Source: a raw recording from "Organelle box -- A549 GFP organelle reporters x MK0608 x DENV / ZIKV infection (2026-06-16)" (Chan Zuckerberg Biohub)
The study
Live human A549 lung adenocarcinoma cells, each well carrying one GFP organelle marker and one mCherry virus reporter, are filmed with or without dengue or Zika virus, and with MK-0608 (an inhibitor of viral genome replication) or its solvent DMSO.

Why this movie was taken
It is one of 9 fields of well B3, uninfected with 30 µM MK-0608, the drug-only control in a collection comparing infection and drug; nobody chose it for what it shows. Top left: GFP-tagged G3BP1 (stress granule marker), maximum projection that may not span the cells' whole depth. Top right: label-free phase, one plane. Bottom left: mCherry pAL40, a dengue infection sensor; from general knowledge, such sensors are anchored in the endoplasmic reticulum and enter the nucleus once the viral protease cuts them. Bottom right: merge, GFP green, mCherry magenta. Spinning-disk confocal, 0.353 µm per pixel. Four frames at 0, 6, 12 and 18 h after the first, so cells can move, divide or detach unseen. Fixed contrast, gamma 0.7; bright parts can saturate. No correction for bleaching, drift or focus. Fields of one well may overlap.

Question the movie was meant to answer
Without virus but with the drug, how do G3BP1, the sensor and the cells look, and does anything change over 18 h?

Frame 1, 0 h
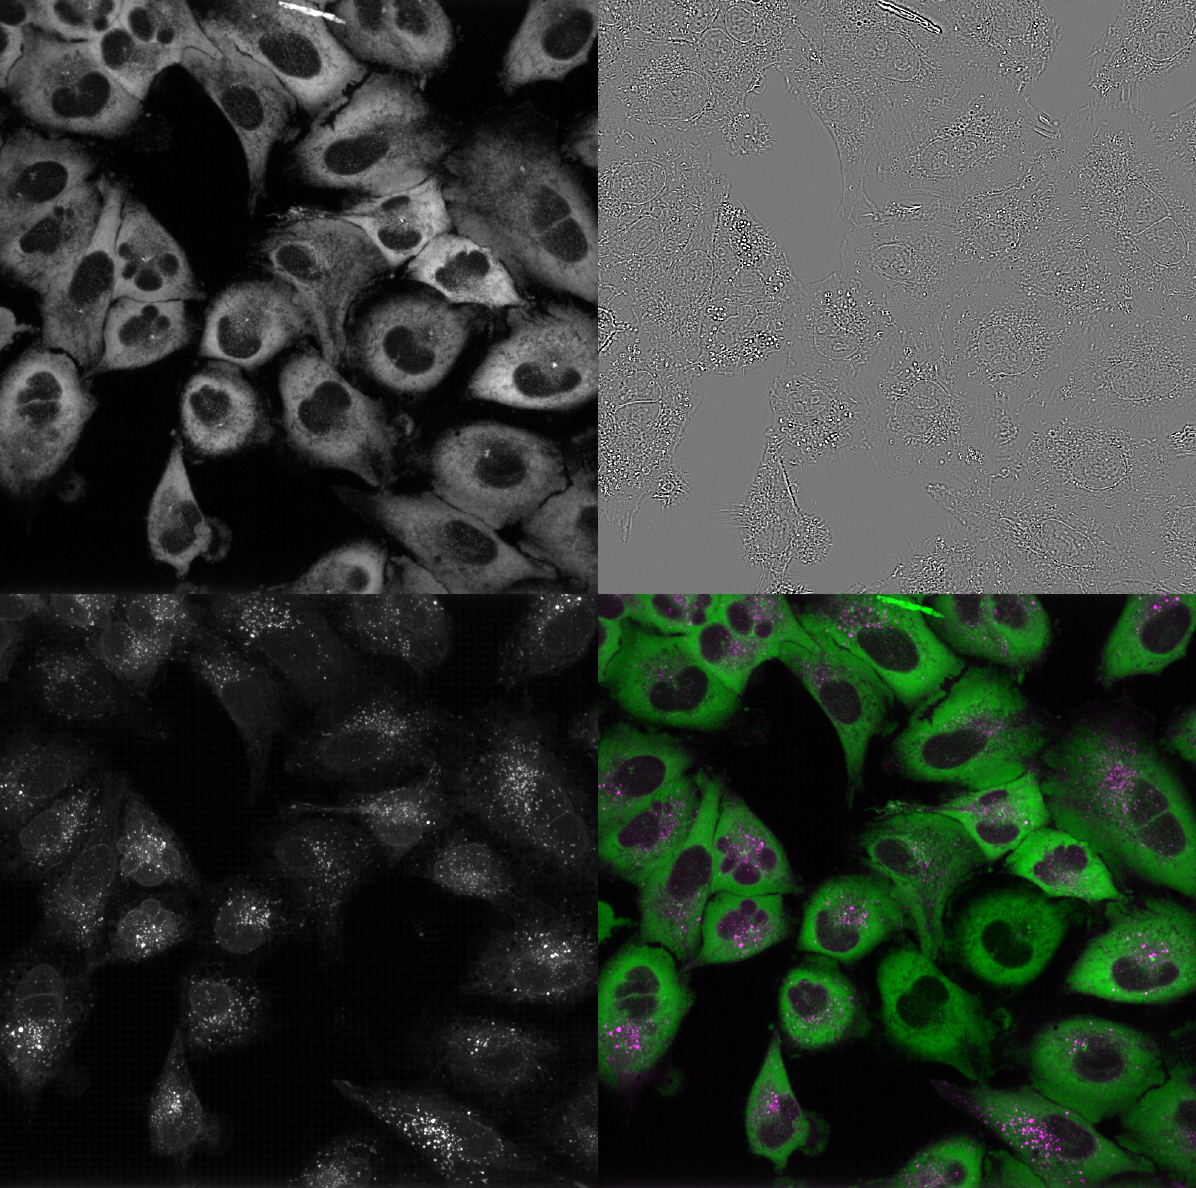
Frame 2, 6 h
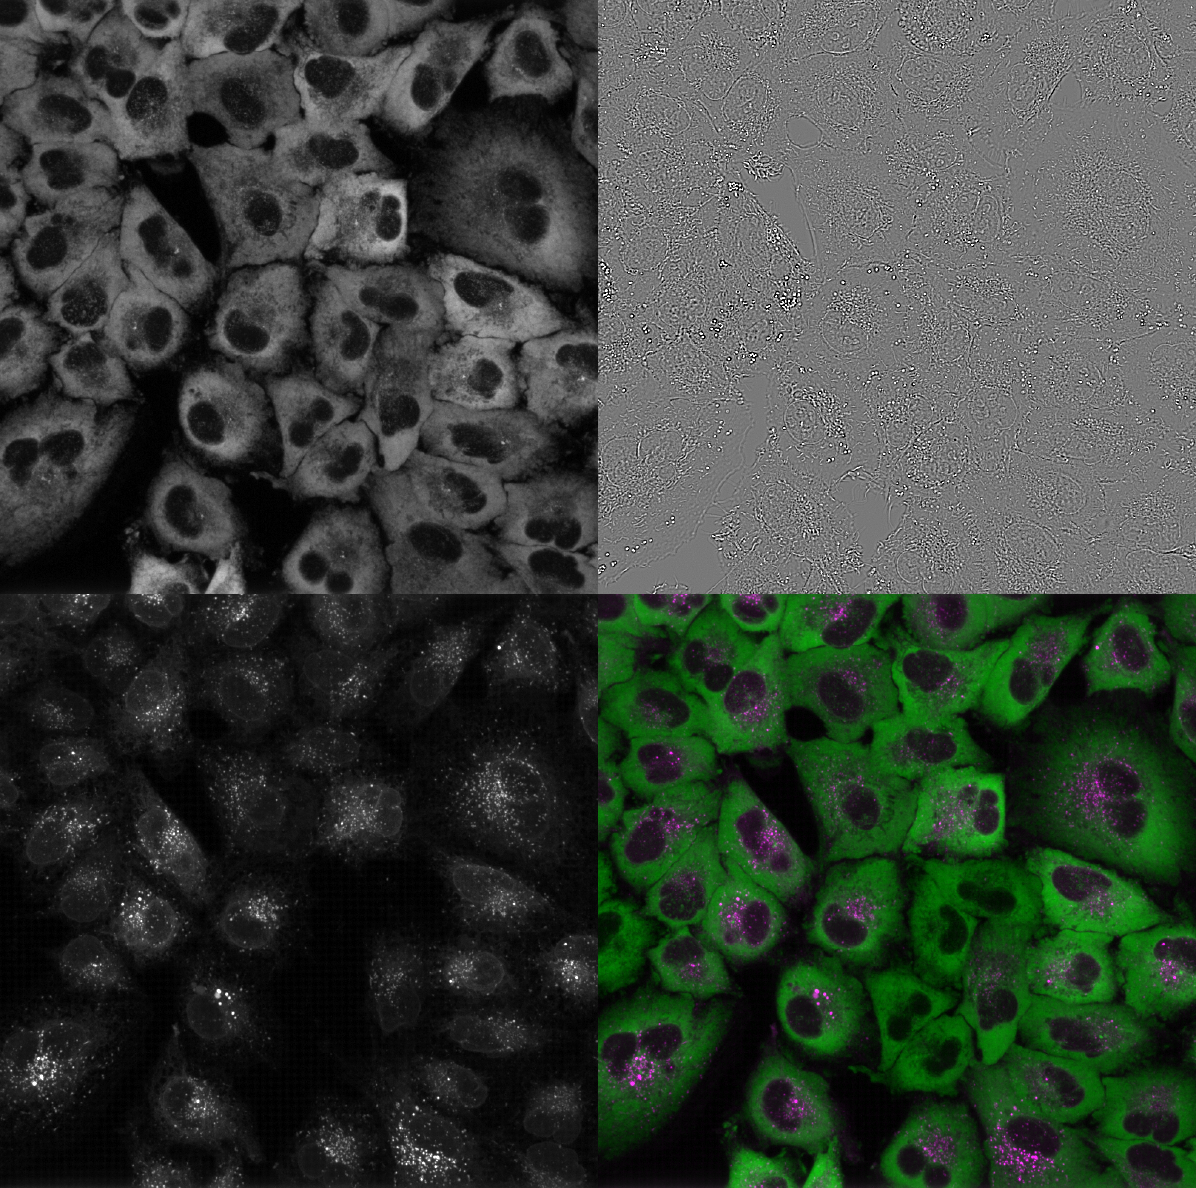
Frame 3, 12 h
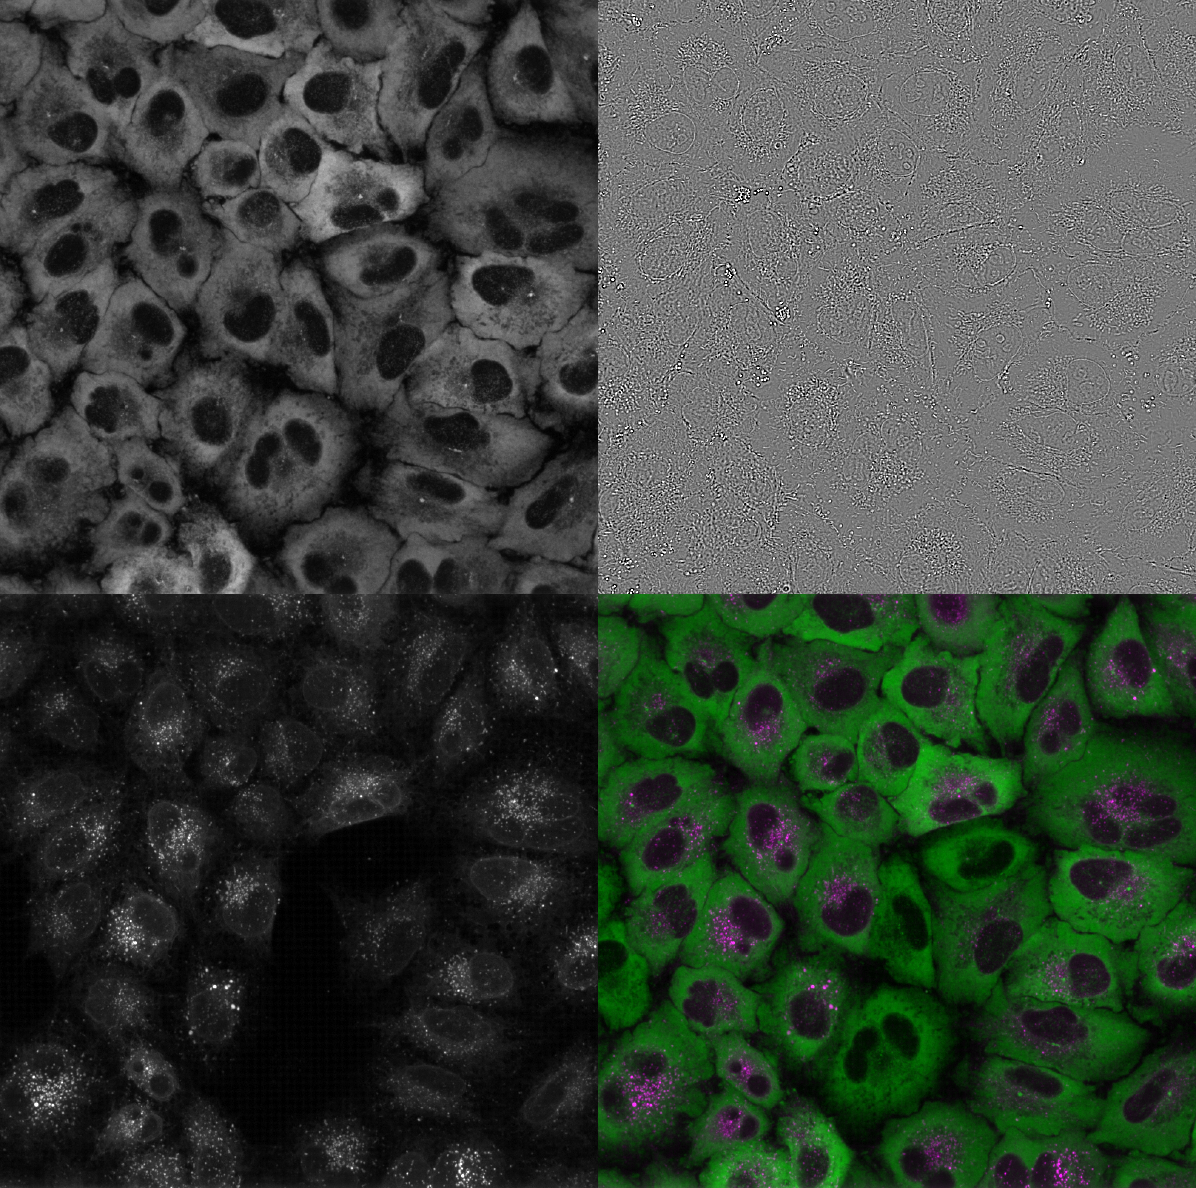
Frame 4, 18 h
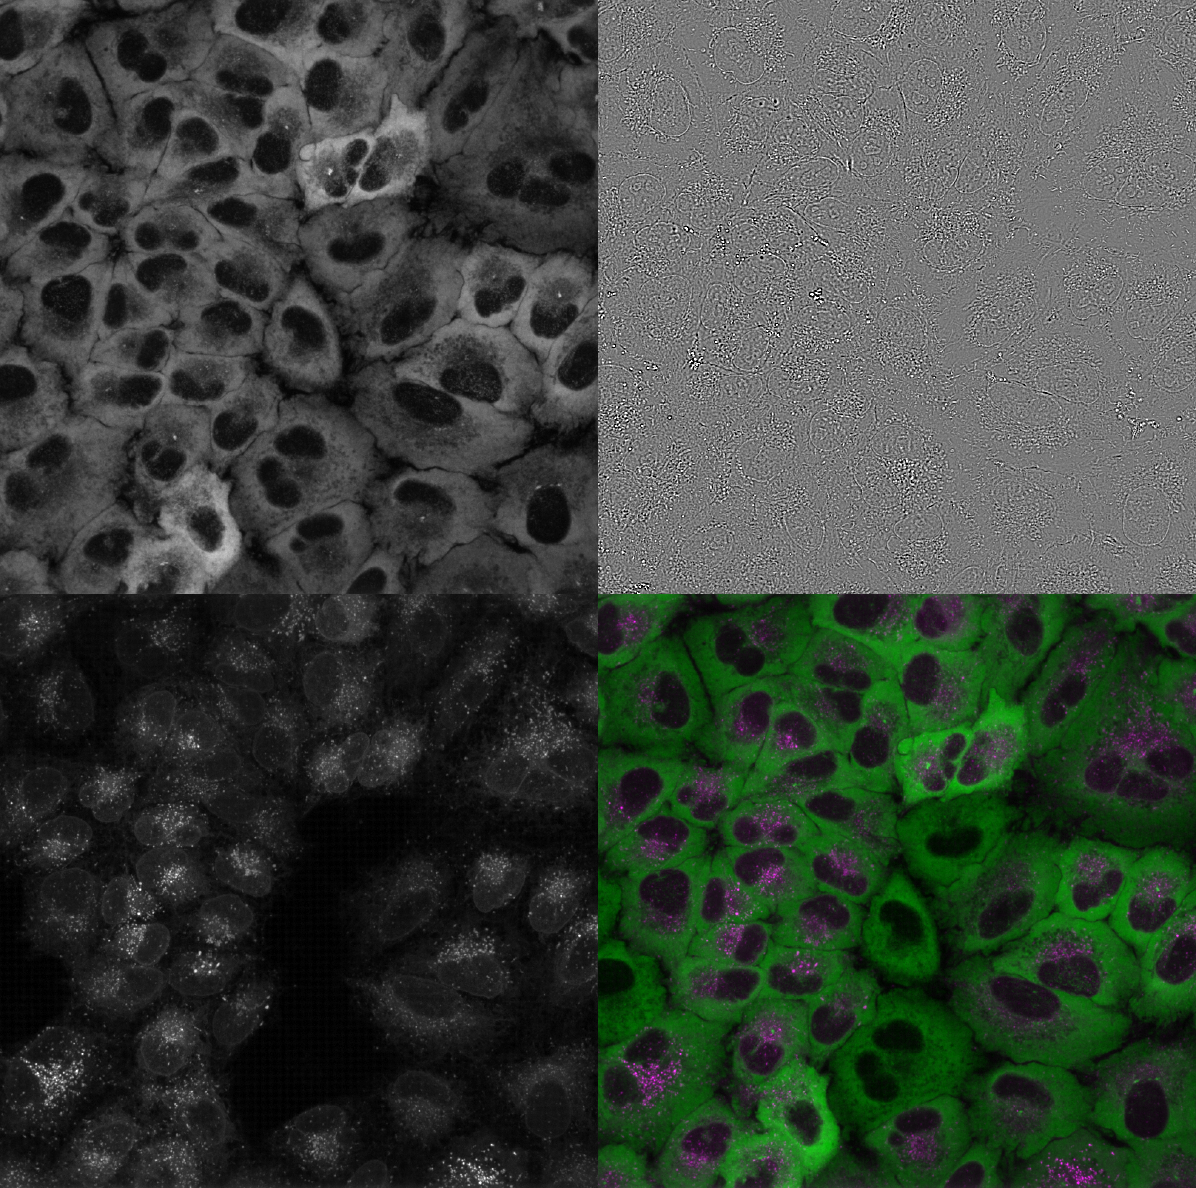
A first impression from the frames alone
Two fully bounded sensor-low neighbours are replaced by one large cell with a bilobed and an oval nucleus, which lasts at least 6 h. Seen: at 6 h the two cells have a boundary along their whole contact. At 12 h one cell with two nuclear units occupies their place, still almost without sensor, and it remains at 18 h. Measured nuclear area is about 240 µm² for the pair and 265 µm² for the single cell, as expected if two nuclei came to share one cytoplasm. Known: sisters joined by an unsevered bridge can regress hours after furrowing. Inference: late cytokinesis failure or fusion of probable sisters, which would help explain how multinucleate cells keep arising in this line without any virus. The merging itself was not caught.

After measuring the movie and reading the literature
Two neighbouring cells apparently become one two-nucleus cell
In one uninfected, drug-treated lung cancer field, two neighbouring cells, probably newly born sisters, were replaced within six hours by one larger cell with two nuclei and about as much marker protein as the pair, and that cell was still there six hours later; this was one of six marked pairs that could be followed.

The merging itself was not filmed, and no membrane, midbody or separate z plane is available, so the mechanism is untested. What follows concerns one event.

Four cells in the lower centre of this uninfected, MK-0608-treated field almost lack the mCherry sensor, a natural lineage mark (2.5-4.6 grey levels against about 25 for the field). They number two at 0 h, four at 6 h, and three at 12 and 18 h. Two to four is best read as two unseen divisions.

At 6 h the lower two are spread cells with re-formed nuclei, parted by a thin dark line that the eye follows along their contact. At 12 h one smoothly outlined cell lies there, with a bilobed and an oval nucleus around one pale centre, and it is still one cell at 18 h.

Protein content supports a merger. Integrated G3BP1 is 643 and 680 for the pair, then 1590 and 1396 for the single cell; the presumed mother had 1384. The whole group stays near constant (2636, 2711, 2590, 2839). A lone survivor would have had to double its protein and nuclei in six hours. Other sensor-low cells stay at the left edge.

Some measurements are unhelpful. The boundary test found only four of six visible contacts, so it cannot exclude a faint wall hidden by the maximum projection. Profiles along the 6 h contact were uneven. The upper pair's G3BP1 dropped from 1388 to 1000 at 12 h and then recovered, which suggests outline error or doubt about which cells contributed. Nuclear areas depend on threshold.

I put two cells becoming one at about 80%: late cytokinesis failure of sisters about 60%, fusion of separated cells about 20%. A projection artefact is the main rival, about 12%.

Of six marked divisions followed for a further frame, one ended this way; the other five pairs stayed apart. All six were in MK-0608 well B3, and no marked DMSO division could be followed, so no effect of the drug can be judged. Multinucleate cells occur in both wells, but one event cannot explain them.

The record has no paper. The phenomenon is known: chrysotile-treated RPE-1 and LC-HK2 daughters regress or fuse 4-16 h into cytokinesis (PMC4891019), and hepatocyte organoid cells regress 0.5-2.5 h after furrowing (PMC11090133). What remains is a probable single case in A549 without virus or fibres, for which I found no report in a few searches. It is ordinary biology, useful as a caution when counting multinucleate cells.

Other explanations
1. Fusion of fully separated cells (sisters after abscission, or an L with a U cell). For: boundary and spread cells at 6 h. Against: no virus or known fusogen; regression is the better documented route. About 20%.
2. Hidden or tilted boundary, or overlap, in the maximum projection: two cells that look like one. For: the path test misses 2 of 6 visible contacts; in the sensor-high, GFP-low group of B_3_3 boundaries cannot be read. Against: smooth common outline, shared pale centre, still so at 18 h after the nuclei had moved. About 12%.
3. One cell left or died and the other became binucleate. Against: it would need to double its G3BP1 (643 or 680 to 1396-1590) and nuclei within 6 h; no debris seen; the sensor-low patch did not shrink (2363 to 3029 µm²). About 5%.
4. An incoming sensor-low cell. Against: the only other such area lies at the left edge, roughly 90 µm away, and is still there at 12 and 18 h. About 3%.

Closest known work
PMC4891019 (opened, passages), the nearest: time-lapse of RPE-1 and LC-HK2 cells; after chrysotile about 20% of mitoses regressed to one multinucleate cell after 4-16 h in cytokinesis (one example at 7 h), and sometimes the bridge seemed resolved before the daughters fused. Same: separate-looking daughters become one multinucleate cell hours later. Differs: fibres, other cells, dense filming; the control described completed to a bridge. What is left as new: one probable case in A549 without virus or fibres, with protein content as supporting evidence.
PMC11090133 (opened, passages): human hepatocyte organoids, regression 0.5-2.5 h after furrowing, 5-8% of M phases. Same: late regression without an added insult. Differs: hepatocytes, earlier, membrane and midbody markers.
PMC5438690 (opened, passages): binucleate cells by failed cytokinesis in tumour spheroids; differs in 3D culture.
PMC6199859 (abstract opening only): polynucleate A549 cells under staurosporine.
PMC5192180, PMC12217976 (abstract openings only): abscission-checkpoint failure or abandoned cytokinesis with DNA bridges.

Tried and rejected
A maximin 'bottleneck' path was discarded because end points fell in dark regions or nuclei; the profile test in the same call was uneven (2 of 9 positions failed). The cheapest-path test found 4 of 6 visible contacts and is weak support only. Phase did not settle it: a line is partly visible at 6 h and not evident at 12 h, but granules dominate. Otsu nuclear areas included the pale centre and were replaced with fixed thresholds. The large right-hand cell going from two nuclei to three between 6 and 12 h was noticed, not traced. The first reader's wider suggestion, that this helps explain multinucleate cells in the line, was rejected as untested on n = 1.

